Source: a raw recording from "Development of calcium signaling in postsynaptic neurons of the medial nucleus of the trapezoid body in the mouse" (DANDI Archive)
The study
The authors image calcium in neurons of the MNTB, an auditory brainstem relay whose cells are each driven by a giant glutamatergic synapse, the calyx of Held. Slices come from mice aged one day to three weeks, spanning hearing onset at about day 12, and receive receptor agonists or trains of electrical stimuli.

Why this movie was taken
It is one of many recordings made to compare receptors and ages, and was not chosen for what it shows. Here NMDA, agonist of NMDA-type glutamate receptors, is applied to a slice from a female mouse at postnatal day 14. Widefield GCaMP fluorescence brightens as calcium rises. Left: fluorescence, not corrected for bleaching. Right: change from the first 40 s, roughly corrected for bleaching (black -4.4%, dark grey none, white +13.3%). Paired light and dark edges there suggest tissue movement, slowly darkening cells may be bleaching, and bands or uniform shifts may be optical. The clip runs 0 to 595 s in 100 frames, about 6 s apart (every second raw frame, pixels binned 4x4). Motion is not corrected. Drug times, dose, scale and genotype are not given.

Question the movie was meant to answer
Does calcium in MNTB neurons of this age change when NMDA is applied, and if so when and in which cells?

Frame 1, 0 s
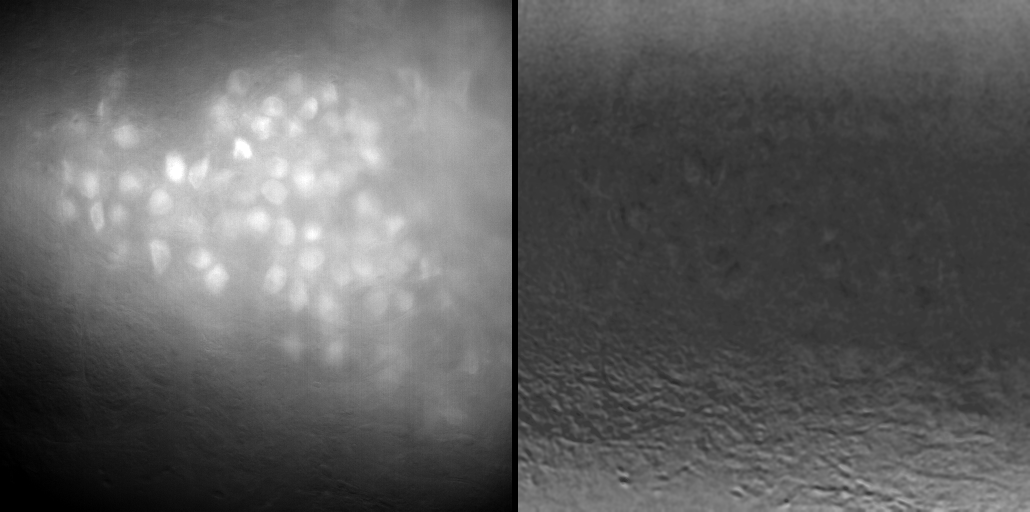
The principal neurons of the MNTB are at rest here, forming a cluster of several dozen rounded, GCaMP-filled cell bodies in a hazy background, probably from out-of-focus cells and processes. In the intact brainstem, a calyx of Held wraps each soma and releases glutamate. Fast AMPA receptors then drive well-timed spikes, which the neuron converts into inhibition of other auditory nuclei. NMDA receptors add a slower current that carries calcium, but magnesium blocks their pore until the cell depolarizes. Other work shows that this current shrinks around hearing onset, so at day 14, about two days past it, the question is how much working receptor remains. Applied NMDA bypasses the calyx and reaches receptors across the neuron directly. Any rise could combine entry through those receptors with entry through voltage-gated channels opened by depolarization.

No soma stands out as a filled bright body in the change map, so no neuron shows a calcium rise against the opening baseline, of which this frame is part. The faint cell outlines fit slight tissue movement, and the broad pale bands, which extend beyond the cells, are probably optical. Some somata are brighter in raw fluorescence, but that could reflect indicator level, focal depth or resting calcium, and does not by itself indicate activity.

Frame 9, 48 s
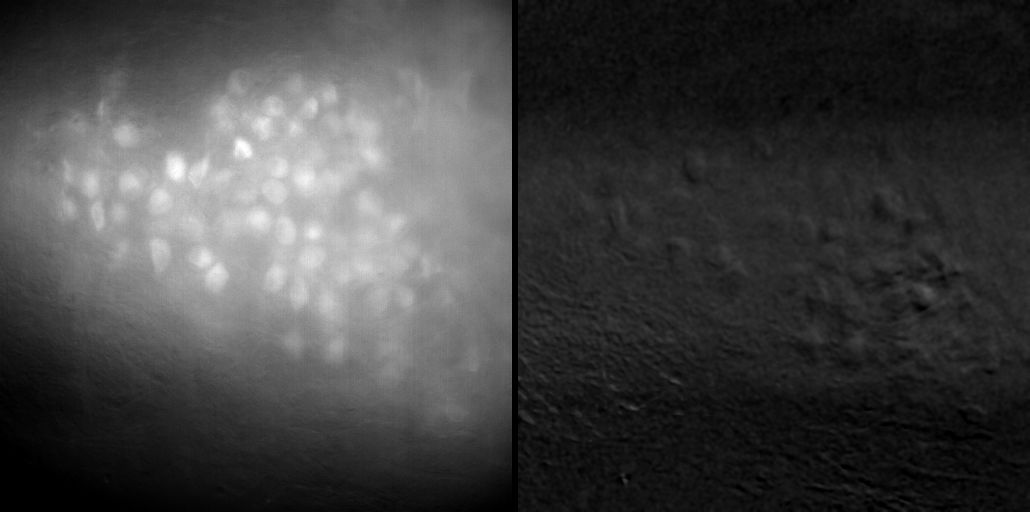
The MNTB neurons still show no convincing calcium rise at 48 s. Their somata keep much the same relative brightness in raw fluorescence, and none fills in against the baseline. What changes is tissue position: from about 30 s, somata on the side of the nucleus next to the diffuse bright haze gain paired light and dark borders, which strengthen through 48 s, with weaker ones at the opposite end. One soma in that group looks slightly pale, but its dark rim fits a small sideways or focal shift better than calcium entry.

The slice is probably drifting or deforming unevenly, perhaps as bath flow changes. Swelling of cells as ions and water enter could also move tissue, but nothing here separates the two. The general darkening reaches tissue beyond the neurons, so it does not indicate falling calcium. Without the drug time, this quiet could mean NMDA has not arrived or that any early response is too small to detect.

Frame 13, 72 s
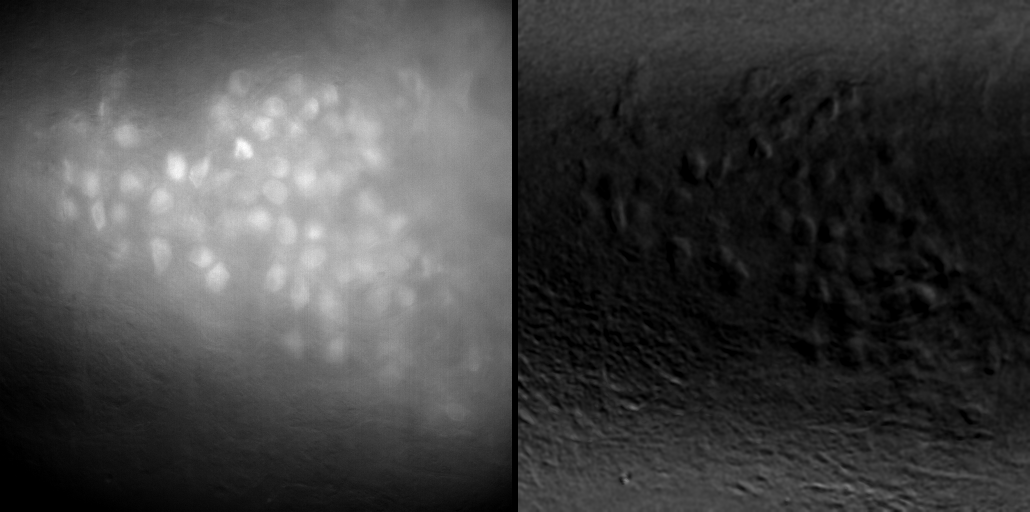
The MNTB neurons still show no convincing calcium rise through 72 s; what progresses is movement of the tissue holding them. Borders that were strongest beside the diffuse haze now mark somata across most of the nucleus, strengthening gradually. Many cells share the same polarity, darker on the side away from the haze and lighter toward it, which fits a small common shift in that direction. Swelling of each soma would more likely change its rim all round, so this weakens that reading, although swelling elsewhere could still push the tissue. Calcium entering through NMDA receptors should instead brighten whole cell bodies, and none fills in.

The nucleus looks darker against the baseline, but surrounding tissue darkens with it, and the pale bands beyond it come and go within about 6 s, so this is probably optical, perhaps with some bleaching. NMDA may not have arrived, and a weak response could be hidden by these shifts.

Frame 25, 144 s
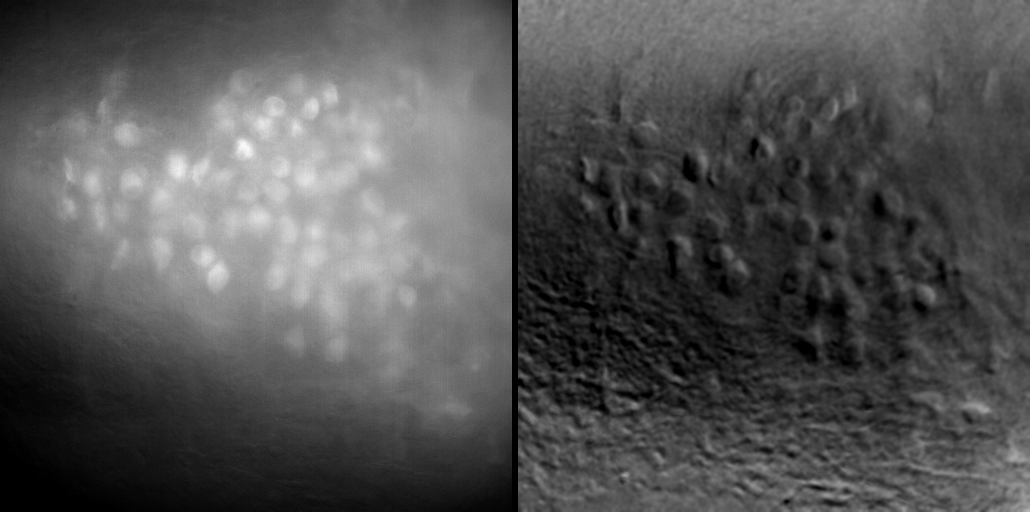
Tissue on the hazy side of the MNTB now shows the first change that could be a calcium response, though the principal neurons do not clearly share it. Until 132 s the somata only gain stronger borders and some look more ring-like, so the tissue is still shifting, probably in focus as well as sideways. Between 132 and 144 s, fluorescence rises across the haze and at its margins with the nucleus. A few blurred patches there stand out, including an elongated one beyond the cell cluster that also brightens in raw fluorescence.

If NMDA is arriving, calcium may be rising first in dendrites, out-of-focus neurons or glia on that side, either because the drug reaches them first or because they respond more strongly. The far edge of the field also pales, however, so part of the rise is probably optical. In-focus somata keep their dark-and-light edges without filling in. Whether the brightening persists and spreads into cell bodies will help separate these readings.

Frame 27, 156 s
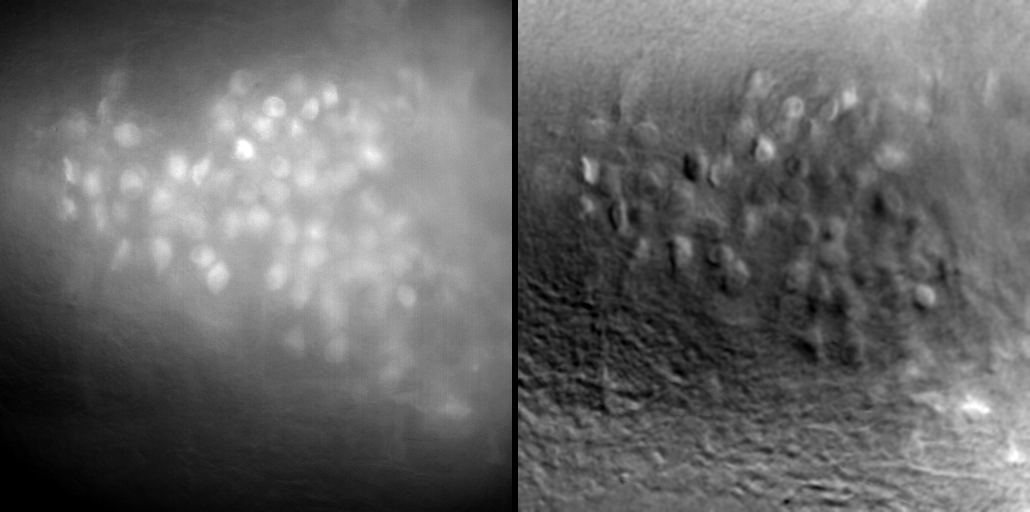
Individual MNTB principal neurons now begin to show a calcium rise, the first convincing somatic response. Between 144 and 150 s, about a dozen somata brighten by 4 to 7% together, most of them in the part of the nucleus toward the haze and away from the outlying patches, with one mid-cluster and one at the far end. The mid-cluster soma switches from dark to bright against the baseline and also brightens in raw fluorescence. By 156 s, roughly a third of the somata that can be followed have gained at least 4%. Nearby somata stay dark or edged, so a shared tissue shift cannot explain this. One of the earliest responders brightens as a ring, probably because GCaMP is largely excluded from its nucleus.

The haze and the patches beyond the cluster keep brightening, which strengthens the 144 s reading that they carry calcium signal, though the far edge still pales too. NMDA has probably arrived. Weak current through magnesium-blocked receptors could depolarize a neuron, relieve the block and open voltage-gated calcium channels, so small differences in receptor number or drug access would stagger the onsets. NMDA could also be exciting other neurons that release glutamate onto these cells.

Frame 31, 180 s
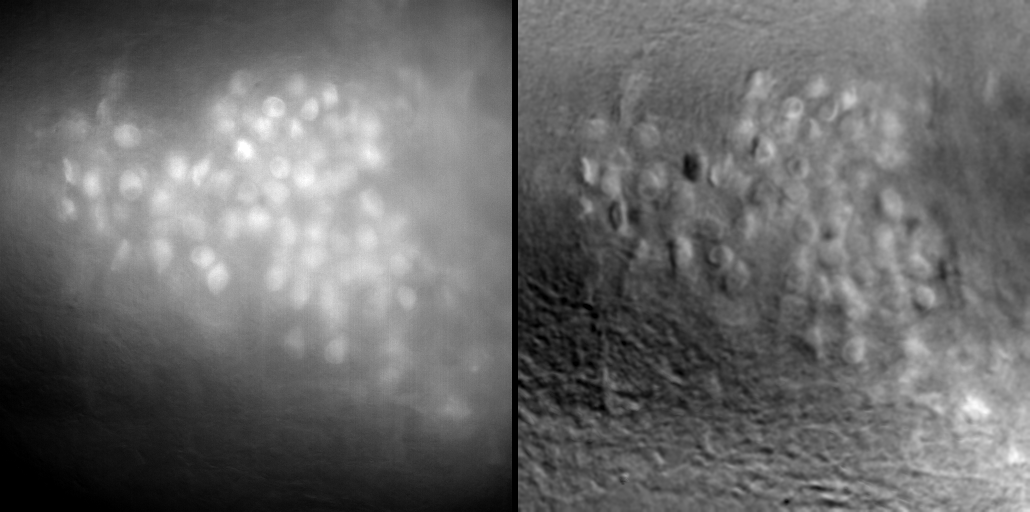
The calcium rise now recruits much of the MNTB, turning a few scattered responders into a population response. Blurred somata at the haze-side margin brighten by 162 s. Many more fill in around 168 s, especially in the half of the nucleus nearest the haze, then strengthen more slowly through 180 s. They also stand out better in raw fluorescence while the neighbouring haze dims, so a uniform optical shift cannot explain them. The haze had risen about 5% by 156 s and has lost about half of that by 180 s. That smooth rise and fall was probably partly a brief calcium response in out-of-focus processes, neurons or glia, although adjoining edges of the field paled with it, so part may be optical. The bright patches beyond the cluster persist.

The staggered recruitment fits NMDA spreading through the slice and cells crossing the depolarization needed for magnesium unblock at different times, but drug access and receptor number cannot be separated here. The early responder mid-cluster has faded somewhat against its surroundings, perhaps through calcium extrusion, receptor desensitization or a focal shift. One soma toward the opposite end stays distinctly dark, so the response is uneven, though displacement or bleaching could mask a rise there.

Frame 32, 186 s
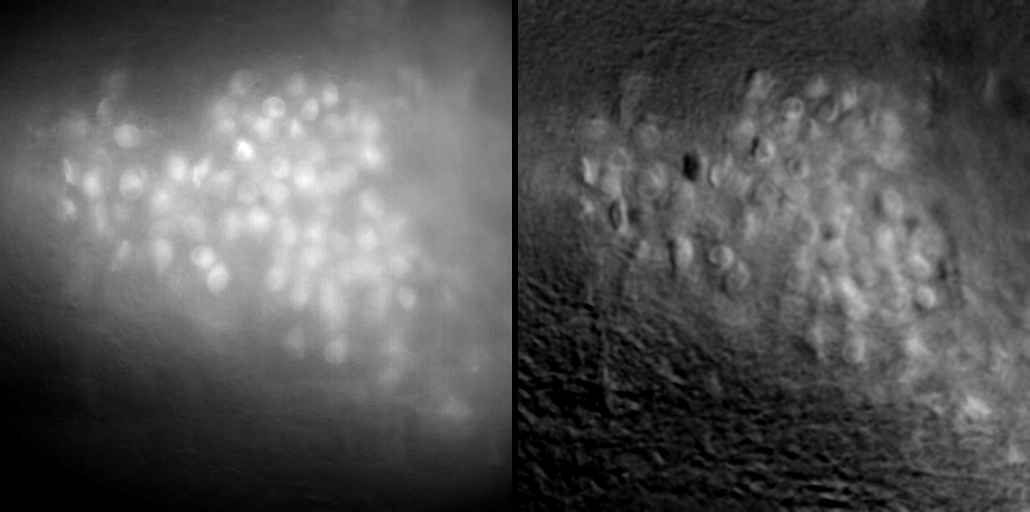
The MNTB neurons are holding their calcium rise and perhaps still adding to it. Between 180 and 186 s the tissue outside the nucleus darkens abruptly on nearly every side, too broadly and quickly to be a fall in cellular calcium, so this is probably another optical shift. Most responding somata keep their brightness through it, and a closely packed group in the lobe toward the patches beyond the cluster even brightens slightly. Relative to its surroundings, then, the nucleus gains signal, including between the cell bodies, where dendrites and out-of-focus neurons probably contribute.

The patches beyond the cluster dim along with the tissue around them, so this is not clear evidence of recovery there. Sustained somatic signal would fit NMDA still being present and calcium entry keeping pace with extrusion, though slow GCaMP decay could also prolong it. The distinctly dark soma has not changed, so it still gives no sign of joining.

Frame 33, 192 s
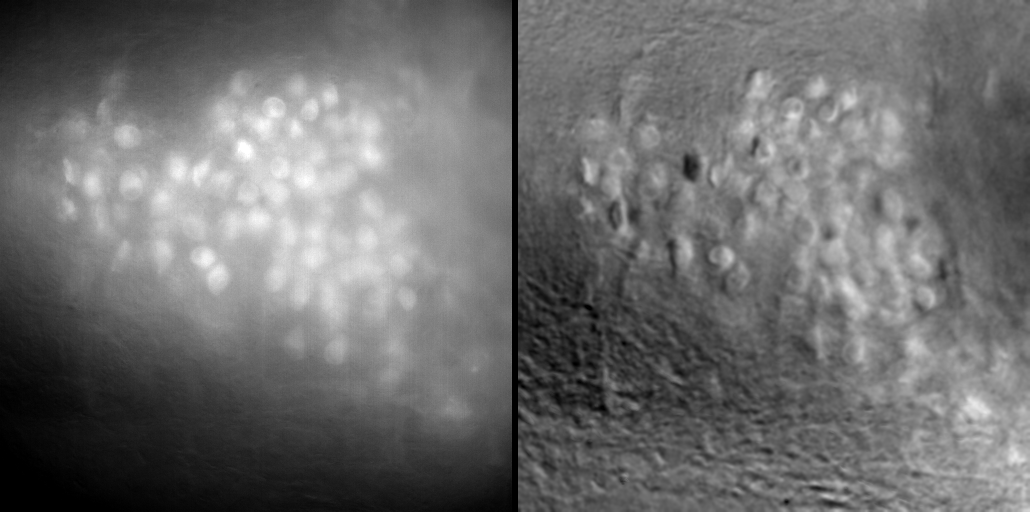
The MNTB neurons keep their calcium raised and are still gaining slightly, with no clear new recruitment between 186 and 192 s. The tissue outside the nucleus, which had darkened abruptly, pales again within one frame, most strongly along the edges of the field away from the haze. A reversal this fast and broad supports an optical cause.

Once both swings have cancelled, the nucleus is about 1% brighter at 192 s than at 180 s, while the haze and the patches beyond the cluster are about 1% dimmer. The small gain suggested at 186 s was therefore real, and it is carried by the cell cluster rather than by the whole field. The patches brighten again with the tissue around them, but not back to their 180 s level, so they may be starting a slow decline rather than rising again. The dark soma remains dark. In the neurons, calcium entry still slightly outpaces extrusion while NMDA is present, or slow indicator kinetics prolong the climb.

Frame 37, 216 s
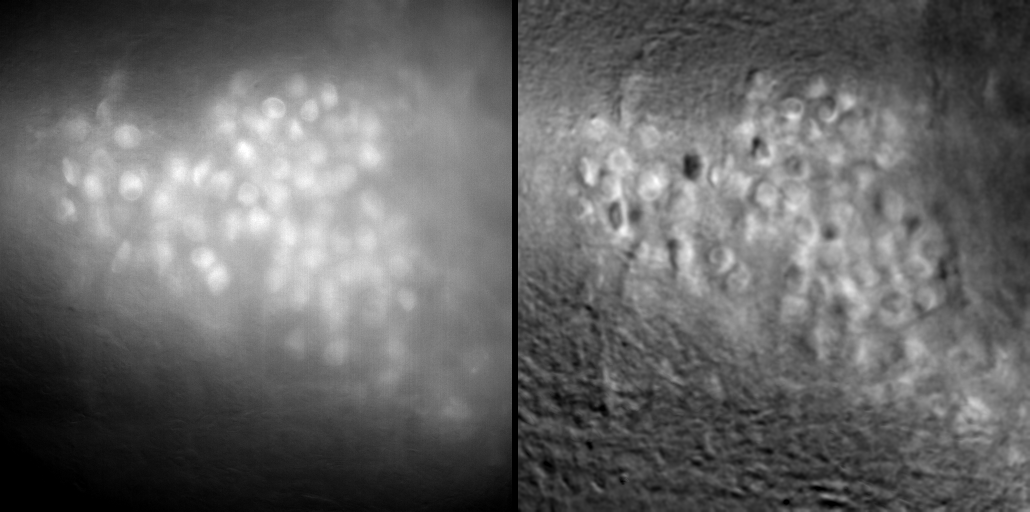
The calcium response is becoming uneven across the MNTB: neurons at the end farthest from the haze are still gaining calcium while much of the haze-side population begins to lose signal. From 192 to 216 s, far-end somata typically gain a further 2 to 3%, while haze-side somata lose between 1 and 2%. One far-end soma fills in steadily from 198 to 216 s and brightens in raw fluorescence, and several neighbours strengthen more modestly. The surrounding tissue also pales, which inflates the gain, but the dark soma among them stays dark, so a broad optical shift cannot explain it all. A faint pale ring nearby had no counterpart in the opening frames and is probably a different cell coming into focus, not a responder.

In the lobe nearest the patches beyond the cluster, somata dim and several become rings with darker centres, and the patches fade too. A bright soma at the cluster's edge, away from the darkening haze, also fades. Early recovery through extrusion or receptor desensitization is plausible, while late far-end cells may reflect slower drug access or later magnesium unblock. However, the haze darkens as well, and a focal shift could produce rings, so the haze-side decline is less certain than the far-end rise.

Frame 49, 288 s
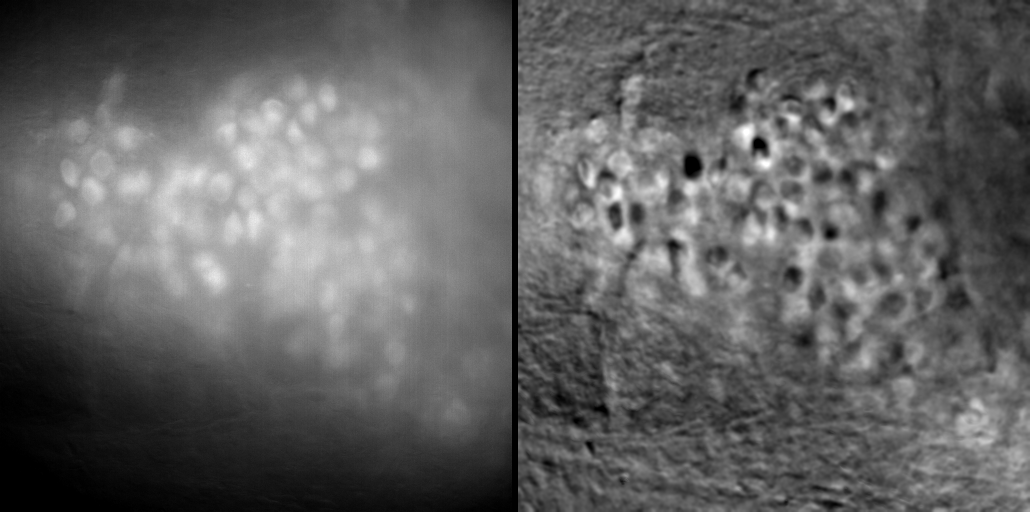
The calcium response is now subsiding across the MNTB, while the tissue moves through focus and a different layer of cells comes into view. The far-end population peaks near 228 s, then fades. Averaged over whole parts of the nucleus, which depends little on the focus of any one cell, fluorescence falls by about 4% from 228 to 288 s, somewhat faster than the neighbouring haze. Falling calcium would fit NMDA washing out, receptors desensitizing, or pumps and exchangers outpacing entry, with some bleaching added.

The cell-by-cell darkening is a poorer guide. From about 240 s, mid-cluster and haze-side somata darken below baseline while the spaces between them stay paler. In raw fluorescence the original somata blur, and others sharpen in new places: a ring at the far end and an elongated pair mid-cluster. The dark shapes therefore mark where cells lay in the opening frames, and some pale shapes are newly focused cells rather than neurons with high calcium. The long-dark soma deepens as it blurs, so its darkness does not show that it failed to respond. The patches beyond the cluster remain pale, so recovery there is slower or incomplete.

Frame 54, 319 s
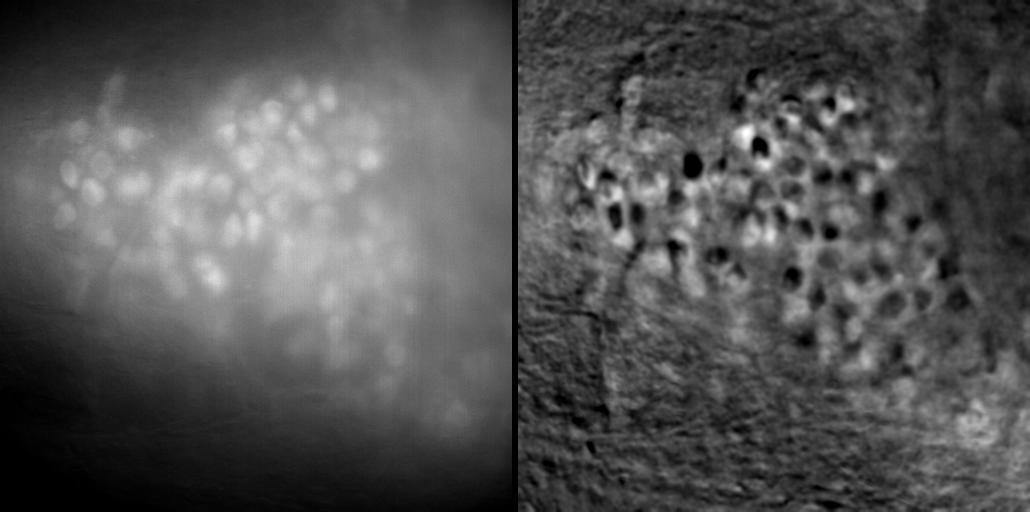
The MNTB neurons continue the decline described at 288 s, with the clearest further loss among far-end somata that had stayed pale. Between 288 and 319 s several of these fade gradually toward their surroundings, and the crisp ring-like soma also dims in raw fluorescence. Averaged over the nucleus, the loss is 2 to 3%, about twice that in the neighbouring haze, which is cell-poor by comparison. Pumps and exchangers clearing calcium as NMDA entry wanes would fit, with late responders recovering late. Tissue around the far end darkens too, however, so some of the loss is probably optical or bleaching.

The slice has not settled. The nucleus keeps creeping in one direction by about a twentieth of a soma diameter in these 31 s, and the original somata keep losing sharpness as others replace them. Most mid-cluster and haze-side outlines deepen only slightly. Their below-baseline pattern fits cells that have left their opening position and focus, perhaps with swelling, better than calcium below rest. The patches beyond the cluster stay pale though slightly dimmer, and no soma shows a convincing new rise.

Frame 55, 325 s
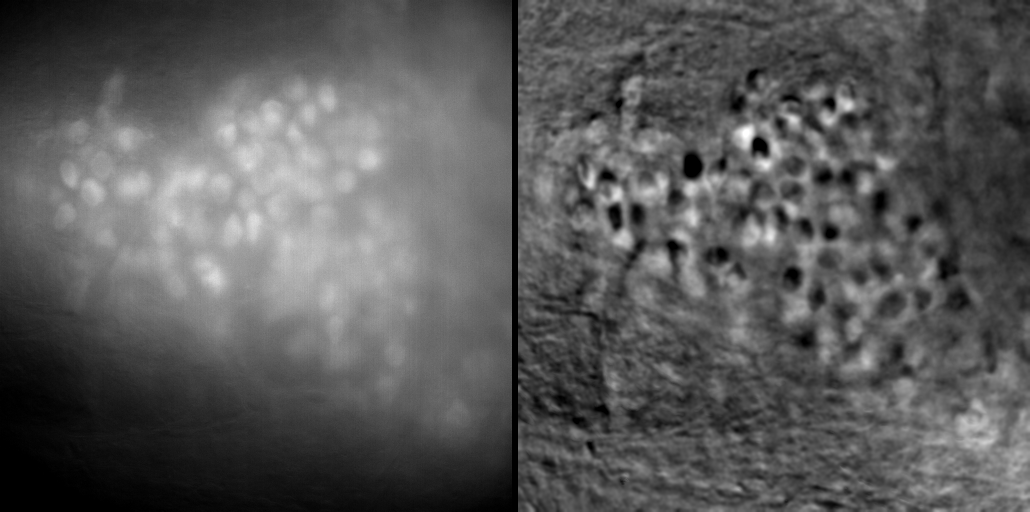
The MNTB neurons did not visibly change their calcium between 319 and 325 s. Dark, edged and pale somata all keep their pattern, including the far-end cells that had been fading, and the patches beyond the cluster stay pale. No cell body newly fills in, so there is no sign of a second response.

The only clear difference is a slight paling of the cell-poor tissue beside the far half of the nucleus. It is diffuse and does not follow any cell, so it is probably another optical fluctuation rather than calcium entering fibres or glia. The unchanged borders mean little over so short a time, because the tissue has been moving slowly and steadily. A quiet 6 s fits neurons late in recovery, with extrusion having cleared most of the load, but it cannot show that they are back at rest, because displacement, defocus and bleaching still hide the true baseline.

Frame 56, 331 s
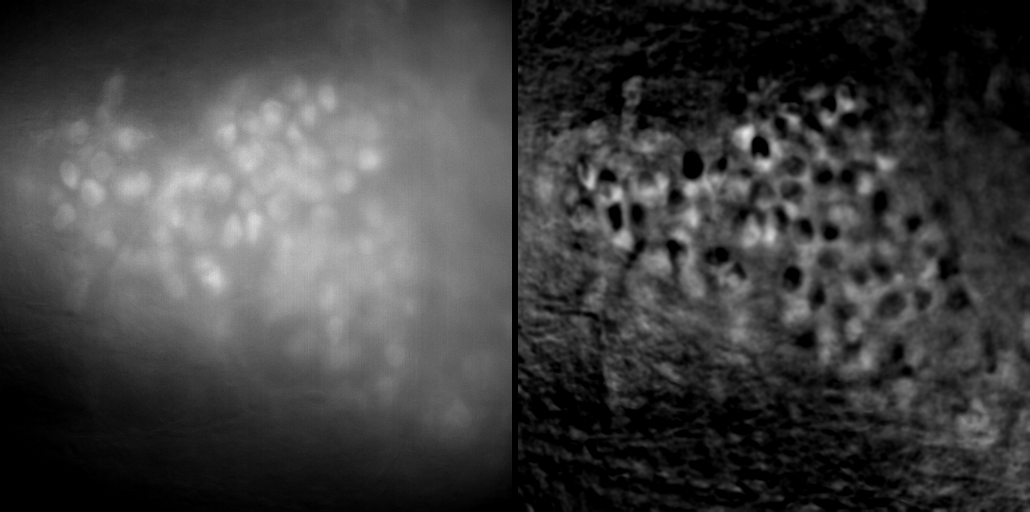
The MNTB neurons show no new calcium event between 325 and 331 s. The whole field darkens within one frame, most strongly in the dim tissue outside the nucleus, while pale, edged and dark somata keep their positions and their contrast with immediate neighbours. A real fall in calcium should follow individual cells and their processes. A sudden loss as broad as this is probably optical.

It is not quite the dip seen at 186 s, which left most of the nucleus nearly unchanged. This time every part of the nucleus loses between 1 and 3% at once, so illumination or collection of light has probably dropped over the whole field, on top of a stray-light change that costs dim tissue a larger fraction. The loss should not be counted as calcium clearance. The patches beyond the cluster dim with their surroundings yet still stand out, so this is not clear recovery there. Since no soma separates from its neighbours, the late decline described at 319 s is neither advanced nor reversed here.

